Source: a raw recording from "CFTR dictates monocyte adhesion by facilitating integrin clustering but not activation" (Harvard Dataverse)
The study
The authors ask how the chloride channel CFTR, mutated in cystic fibrosis, bears on monocyte adhesion and the integrins involved. Flow-chamber recordings were made on three days, with or without the chemokine CCL2 and with 0, 10 or 50 uM CFTR inhibitor.

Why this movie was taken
It is one of many short fields recorded for the adherence assay; 'Adherence' names the assay, not what each cell does. Condition: CCL2 present, 10 uM CFTR inhibitor (compound and timing not recorded). The cells are monocytes of unrecorded source (human blood monocytes elsewhere in the study). The paper describes a chamber coated with P-selectin and ICAM-1. Single-panel transmitted light with DIC-like relief, no fluorescence; integrins are not labelled. Dark bands at top or bottom appear to be channel walls. Flow is right to left (inferred from motion). 512 x 512 px, about 0.97 um per pixel (inferred); 30 raw frames, 0.1 s apart (inferred), 0 to 2.9 s, fixed contrast, no registration or shading correction. Shear stress and time since perfusion began are unknown, no addition during the movie is recorded, and cell density differs between fields.

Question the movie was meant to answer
With CCL2 and 10 uM CFTR inhibitor, how many monocytes in the field stay in place under flow, and how many move?

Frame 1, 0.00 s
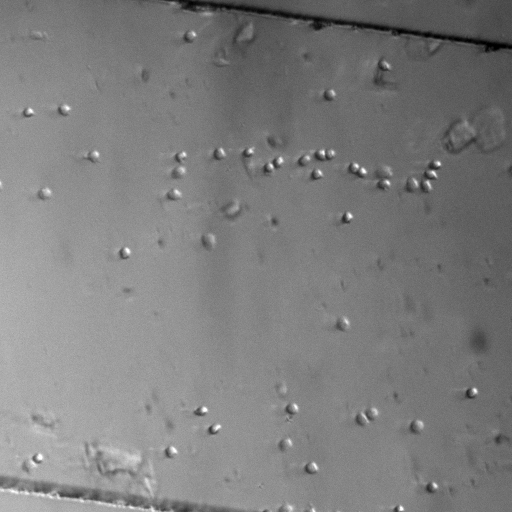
Monocytes in this chamber are meeting an imitation of an inflamed vessel wall. In blood vessels, P-selectin catches passing monocytes through PSGL-1, with bonds that form and break fast enough to let the cell roll. CCL2 then signals through CCR2, a G-protein-coupled receptor, to switch integrins such as LFA-1, Mac-1 and VLA-4 to higher affinity. With ICAM-1 as the ligand on this coating, LFA-1 and Mac-1 are the likely anchors that would turn rolling into arrest. The experiment asks whether partly blocking CFTR with 10 uM inhibitor alters that step, read out as which cells hold against the flow.

At this moment roughly 40 monocytes lie between the channel walls, nearly all compact and round, about 12 um across, without the broad, flattened edges of a spread, crawling cell. They are therefore either freshly captured or held without spreading. About half gather in a loose band along the flow axis, some touching as pairs or short chains. That could reflect uneven coating, local flow, or bound cells snagging others, which one frame cannot separate. Slightly blurred cells may sit higher above the surface. A single frame cannot distinguish arrested, rolling and drifting cells; displacement in later frames will.

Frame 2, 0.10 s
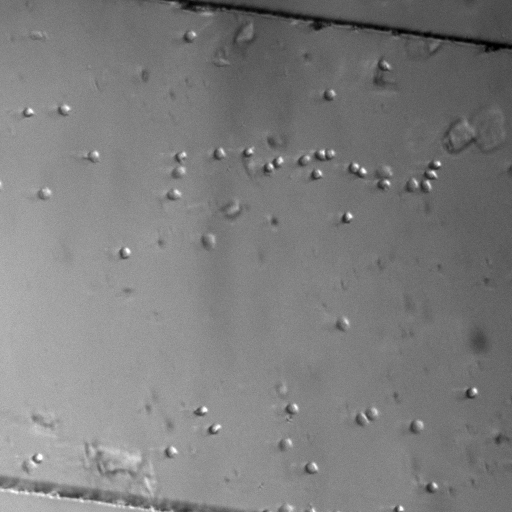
Every monocyte I can follow holds its place over this tenth of a second, including the cells in the band, the touching pairs and the isolated ones. A cell carried freely near the wall would typically move many micrometres in this time, so these cells are probably bound, provided flow is running. No cell visibly drifts through between these two frames to confirm that it is.

The interval is too short to identify the bond. Selectin rolling at a few micrometres per second would shift a cell by less than a pixel, so P-selectin tethering with slow rolling and integrin-mediated arrest on ICAM-1 would look the same here. The blurred, paler cells also stay put, which argues against their being suspended in the stream; they may be attached at a different focal height or differ optically. The cells remain round, but a tenth of a second is far too brief to judge spreading.

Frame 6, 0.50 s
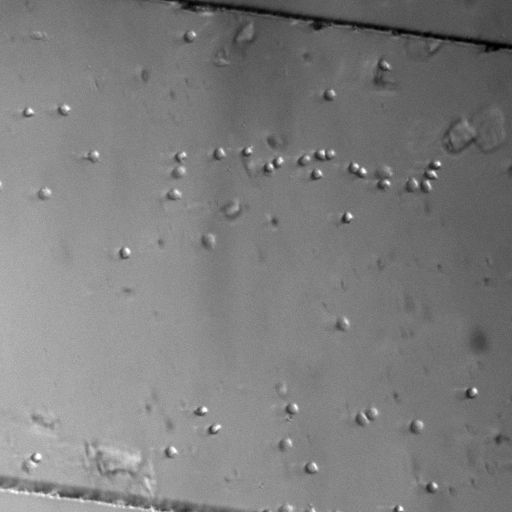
Two monocytes now give slightly under flow while nearly all the rest hold. One sits at the downstream part of the crowded band and the other rests against a paler cell near the lower channel wall. Each edges downstream by roughly 1 to 1.5 µm over 0.4 s, about 3 to 4 µm/s. Their neighbours stay fixed, the paler cell included, so the whole field has not shifted. A third cell, cut off by the lower image edge, creeps the same way by about a quarter of a micrometre. The shared direction gives the first, modest sign that flow is acting on these cells.

Such small steps fit slow rolling on P-selectin, with trailing bonds breaking as new ones form ahead. A cell pivoting or stretching its tethers before settling again would look the same, and later frames should separate the two. The wall cell's paler neighbour lies downstream of it and touches it, so it may also be obstructing the way. The others now hold for half a second, which makes firm arrest more likely but cannot exclude very slow rolling. No freely carried cell is evident.

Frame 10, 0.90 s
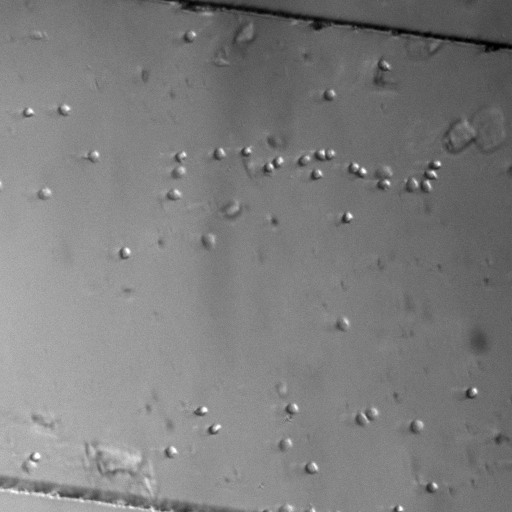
The two slowly yielding monocytes keep creeping the same way, while nearly all the rest of the population still holds. The cell beside the lower wall moves about 1 µm downstream, nearly pausing until 0.8 s and covering half of that distance in the last 0.1 s; it is still upstream of its paler neighbour and in contact with it. The cell in the band advances by about 0.7 µm, and the cell at the image edge by only about 0.2 µm. Continued movement in one direction makes slow rolling more likely than a single pivot, with P-selectin bonds probably releasing behind each cell as others form ahead. Each has still travelled well under one cell diameter, however, so gradual stretching of membrane tethers remains possible.

The other monocytes stay within about 0.1 µm over 0.9 s. That is far slower than the yielding cells and fits integrin-supported arrest, probably on ICAM-1. It suggests that 10 µM inhibitor is compatible with holding, but without a control field it does not show whether adhesion was changed. Just before 0.9 s a small body, roughly 2 µm across, appears at the downstream edge of one holding cell in the band; it could be a membrane bleb or a particle the cell has caught.

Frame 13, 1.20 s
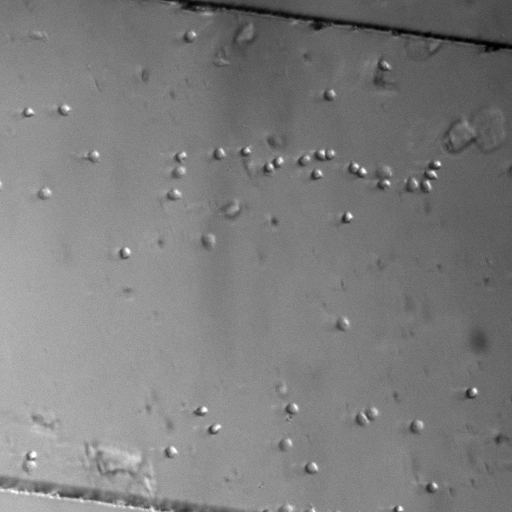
The monocyte beside the lower wall gives way much faster, making slow rolling the better reading for this cell. It moves roughly 3.5 µm downstream in 0.3 s, about 12 µm/s and four times its average pace so far, speeding up from one tenth of a second to the next. Such stop-and-go motion fits a few P-selectin–PSGL-1 bonds: the cell hangs on its loaded trailing bonds, then lurches when some break and new ones catch it. It also sidesteps by almost a micrometre away from its paler neighbour as it draws level, while that neighbour stays put. The cell may therefore have been held back partly by the neighbour and freed once it could skirt round it. With about half a diameter covered in total, a pulled-out membrane tether could still explain part of the travel, and rotation is not resolved.

The band cell creeps on by about 0.7 µm, mostly in the last 0.1 s. The other monocytes hold, including those in pairs and chains, consistent with integrin-supported arrest despite the inhibitor. The moving cell shows that flow persists, at least near that wall.

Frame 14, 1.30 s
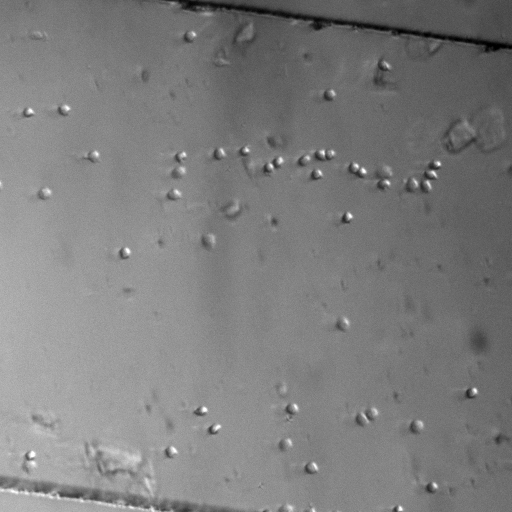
The monocyte beside the lower wall keeps yielding without re-arresting. It moves about another 1.2 µm downstream in 0.1 s, similar to its pace since 1.00 s, and is now almost level with its paler, stationary neighbour. Continued travel after the lurch suggests that new bonds are slowing this cell but not stopping it, as expected when P-selectin–PSGL-1 bonds carry the load without enough engaged integrin. A membrane tether still lengthening under drag remains possible, and so does a cell rounding an obstacle, since it is still touching its neighbour.

The band cell now slips too, by about 1.1 µm in this tenth of a second after creeping at about 2 µm/s through most of the first second. It is therefore also moving unevenly, as if a loaded bond or tether had just given way.

The other monocytes hold, including those touching in pairs and chains. Yielding therefore remains a property of individual cells, perhaps reflecting differences in integrin activation or local ligand density, which this unlabelled movie cannot distinguish.

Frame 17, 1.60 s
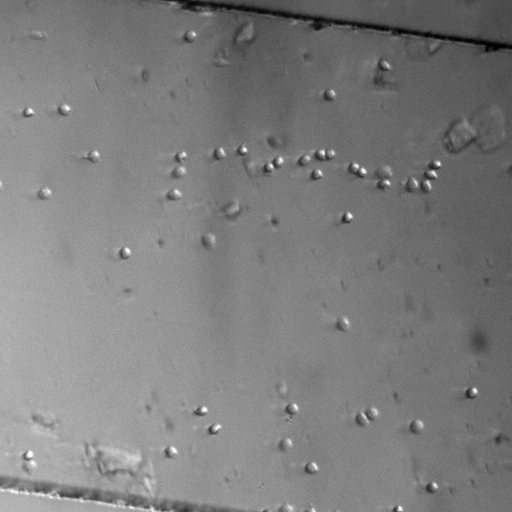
Both yielding monocytes keep moving downstream, and the one in the band advances by more than 2 µm in 0.3 s, over half of it before 1.40 s and progressively less afterwards. As it slips, a small projection on this cell that had trailed upstream swings to point across the flow. The cell body is therefore turning as well as translating, which suggests a pivot about a remaining attachment after a rear bond or tether let go; fresh P-selectin–PSGL-1 bonds would then brake it. The cell beside the lower wall also travels about 2 µm, slowing to about 6 µm/s until 1.50 s before speeding up again, and its centre is now slightly past that of its stationary paler neighbour. This hesitation fits a brief increase in bond load, or friction against the neighbour; transient integrin binding could do the same. Neither cell has clearly travelled a full diameter, so tether extension remains possible.

The other monocytes hold, including those close to the moving band cell. On one of them the small body at its downstream edge shifts about 2 to 3 µm downstream and stops, while the cell itself does not move. With yielding now clear in two distant regions, flow probably acts across much of the chamber, strengthening the case that the stationary cells are load-bearing and firmly arrested.

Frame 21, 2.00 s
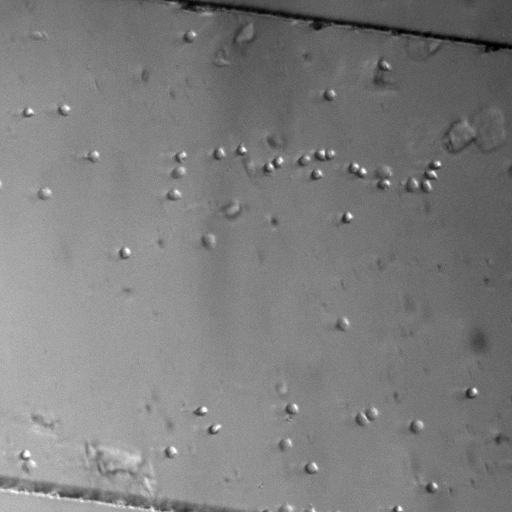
The monocyte beside the lower wall keeps losing ground to the flow. It moves almost 3 µm downstream in 0.4 s, about 7 µm/s, and is now clearly ahead of its paler neighbour, which stays put. Since the start it has covered roughly one cell diameter without arresting. That strengthens the case for slow rolling, probably through P-selectin–PSGL-1 bonds, with too few engaged integrins to stop it. A lengthening membrane tether is still possible, because tethers of neutrophils rolling on P-selectin can reach 2 to 30 µm [PMC4928115].

The band cell slows to about 1 µm over the same interval, as if more bonds were again sharing the load. The monocyte cut off by the lower image edge is now recognisable as a third, much slower yielder: it has crept steadily to a total of about 1.3 µm, some 0.6 µm/s.

The other monocytes hold, nearly all within about 0.1 µm over the 2 s, which limits steady motion to under a tenth of a micrometre per second. This fits integrin-supported arrest on ICAM-1 despite 10 µM inhibitor. No cell is carried through.

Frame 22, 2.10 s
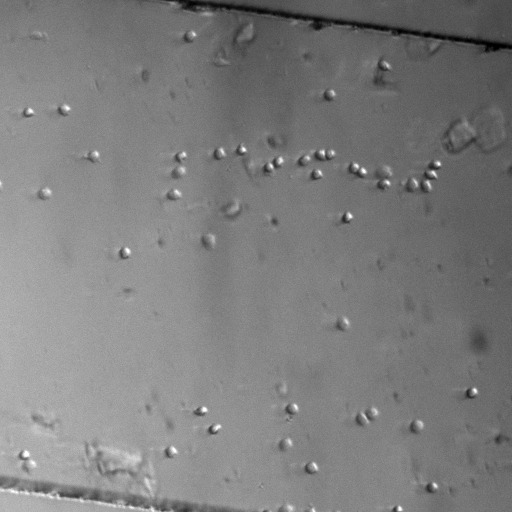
The monocyte beside the lower wall is still being carried slowly downstream, with no sign of arrest. It moves about 1 µm in 0.1 s, roughly 10 µm/s, comparable to its average of about 7 µm/s over the previous 0.4 s; a step this small cannot show a real acceleration. The cell stays round and draws further ahead of its stationary, paler neighbour. This continues to fit P-selectin–PSGL-1 bonds that slow the cell without anchoring it, although a lengthening membrane tether could still give the same motion.

The band cell shows no clear step, consistent with a hold between slips, but 0.1 s is too short to tell a hold from slow creep. The other monocytes also stay put, as expected if integrins, probably bound to ICAM-1, are carrying the load. So close to a moving cell, the paler neighbour's stability again points to differences between individual cells or their contact sites, rather than a local loss of flow.

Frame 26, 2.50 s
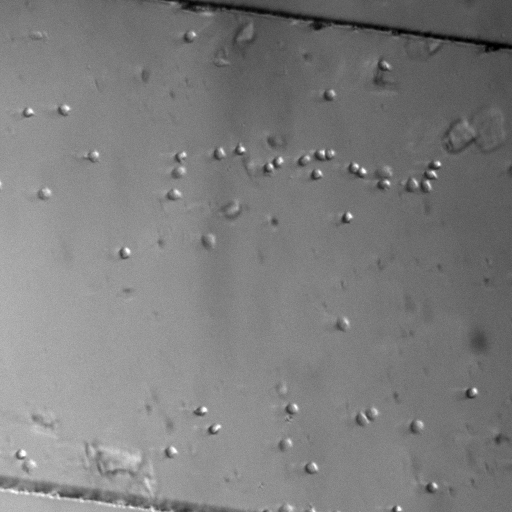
The monocyte beside the lower wall is still failing to arrest. It moves about 3 µm downstream in 0.4 s, close to 8 µm/s and fairly evenly, without the lurches and hesitations seen while it was passing its neighbour. It is now coming clear of that cell, so contact between the two may have contributed to its earlier unevenness. Its total travel is now clearly more than a cell diameter, so slow rolling remains the best reading, with P-selectin–PSGL-1 bonds probably breaking and re-forming often enough to give a steady pace, although a stretching tether could also slow it.

The band cell creeps on by roughly 1 µm, at about 3 µm/s, so it has not settled after its slip. The monocyte cut off by the lower image edge advances another 0.7 µm, faster than before; its total of about 2 µm confirms that it too is yielding.

The other monocytes hold, including the paler neighbour and the touching pairs and chains. Firm adhesion therefore remains the majority state in this field despite 10 µM inhibitor.

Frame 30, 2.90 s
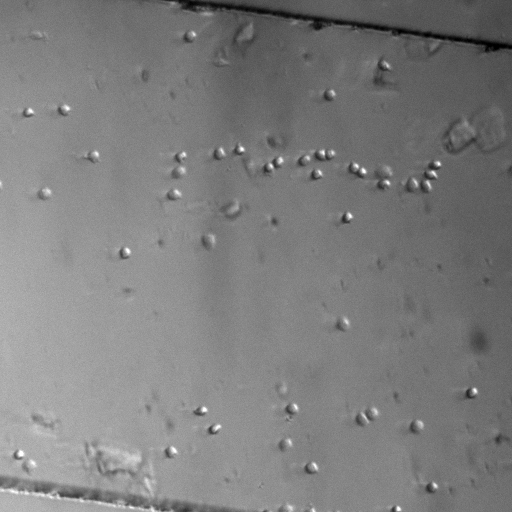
The monocyte beside the lower wall still has not arrested by the end of the movie. It moves about 2 µm downstream in 0.4 s, slowing to about 4 to 5 µm/s. It has travelled some 18.5 µm in all, averaging about 6 µm/s, as expected if P-selectin–PSGL-1 bonds slow it with too little integrin support to stop it. The band cell gains roughly another 0.7 µm but remains within one cell diameter of its start, so slow rolling and a stretching tether both remain possible. The cell cut off by the image edge edges downstream again to a total of about 2.7 µm, making it a third, slow yielder.

The other monocytes, just over 40, stay within about 0.1 µm over 2.9 s, limiting steady motion to roughly 0.05 µm/s. The one exception is an elongated cell in the lower part of the channel that leans downstream by about 0.3 µm, perhaps straining its attachments without releasing them. Such stillness favours integrin-supported arrest, probably on ICAM-1, though the cells show no spreading, which usually takes longer. Holding clearly predominates with CCL2 and 10 µM inhibitor; whether CFTR inhibition shifted that balance needs matched control fields.

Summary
Monocytes in this chamber face a simplified inflamed vessel wall. In other work, P-selectin catches leukocytes through PSGL-1 and lets them roll, and chemokine signals such as CCL2 activate integrins that can arrest them on ICAM-1. Here most monocytes were already attached at 0 s and stayed within about 0.1 µm until 2.9 s, limiting steady motion to about 0.05 µm/s. Two yielded visibly by 0.5 s. The one beside the lower wall travelled about 18.5 µm (roughly 6 µm/s), surging to about 12 µm/s after 0.9 s as it sidestepped round a stationary neighbour, drawing level near 1.3 s and never arresting. The one in the band moved about 9 µm (roughly 3 µm/s), with a sharp slip at 1.2 to 1.5 s during which it also turned. A third, cut off by the image edge, crept about 2.7 µm. The shared direction suggests flow was acting. Slow rolling probably explains the wall cell; tether stretching or pivoting remains possible for the others. The holding cells fit integrin-supported arrest, but no molecule was seen. No cell visibly spread.

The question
The movie answers the counting question fairly clearly, but the CFTR question not at all. There are about 45 monocytes, counting pale and edge-cut cells. Three move, leaving about 42 in place, or well over 90%. Comparing 0.00 with 2.90 s shows this best; 0.90, 1.30 and 2.10 s show that the motion is progressive. No freely carried cell was evident. "In place" means for 2.9 s under unknown shear: later detachment could be missed. One field does not represent its condition. Among three other fields with CCL2 and 10 µM inhibitor, one also mostly held, but in two about half or more of the cells slipped downstream. One CCL2 field without inhibitor mostly held, and in one field with neither most cells slipped. Field-to-field spread is thus large, so judging the inhibitor requires many matched fields at 0, 10 and 50 µM, with and without CCL2, at known shear and time.

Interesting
First, neighbouring monocytes behave differently: one passes a paler cell that holds (1.30 to 2.90 s). They may differ in integrin activation, contact time or subset, or the ligand may be patchy. The difference is certain, its cause unknown. Staining for activated integrins and CD14/CD16, alongside ligand imaging, could test this.

Second, both main movers travel unevenly. The wall cell nearly pauses at 0.5 to 0.8 s, then surges while rounding its neighbour, and runs more steadily once past it, so contact may have held it back. The band cell's slip and turn look like a rear attachment letting go. In neutrophils on P-selectin, breaking one tether makes the cell jump forward [PMC4928115]. I am confident of the pattern but not the mechanism. Faster, higher-magnification imaging with P-selectin or integrin blockade and a membrane dye could separate these.

Third, nearly half the monocytes lie in a band along the flow, often touching. Bound cells may catch passing ones, as other leukocytes do through PSGL-1 and L-selectin, or the coating may be uneven. Confidence is low because no capture was seen. Recording from first perfusion, mapping the coating and blocking L-selectin would test this.

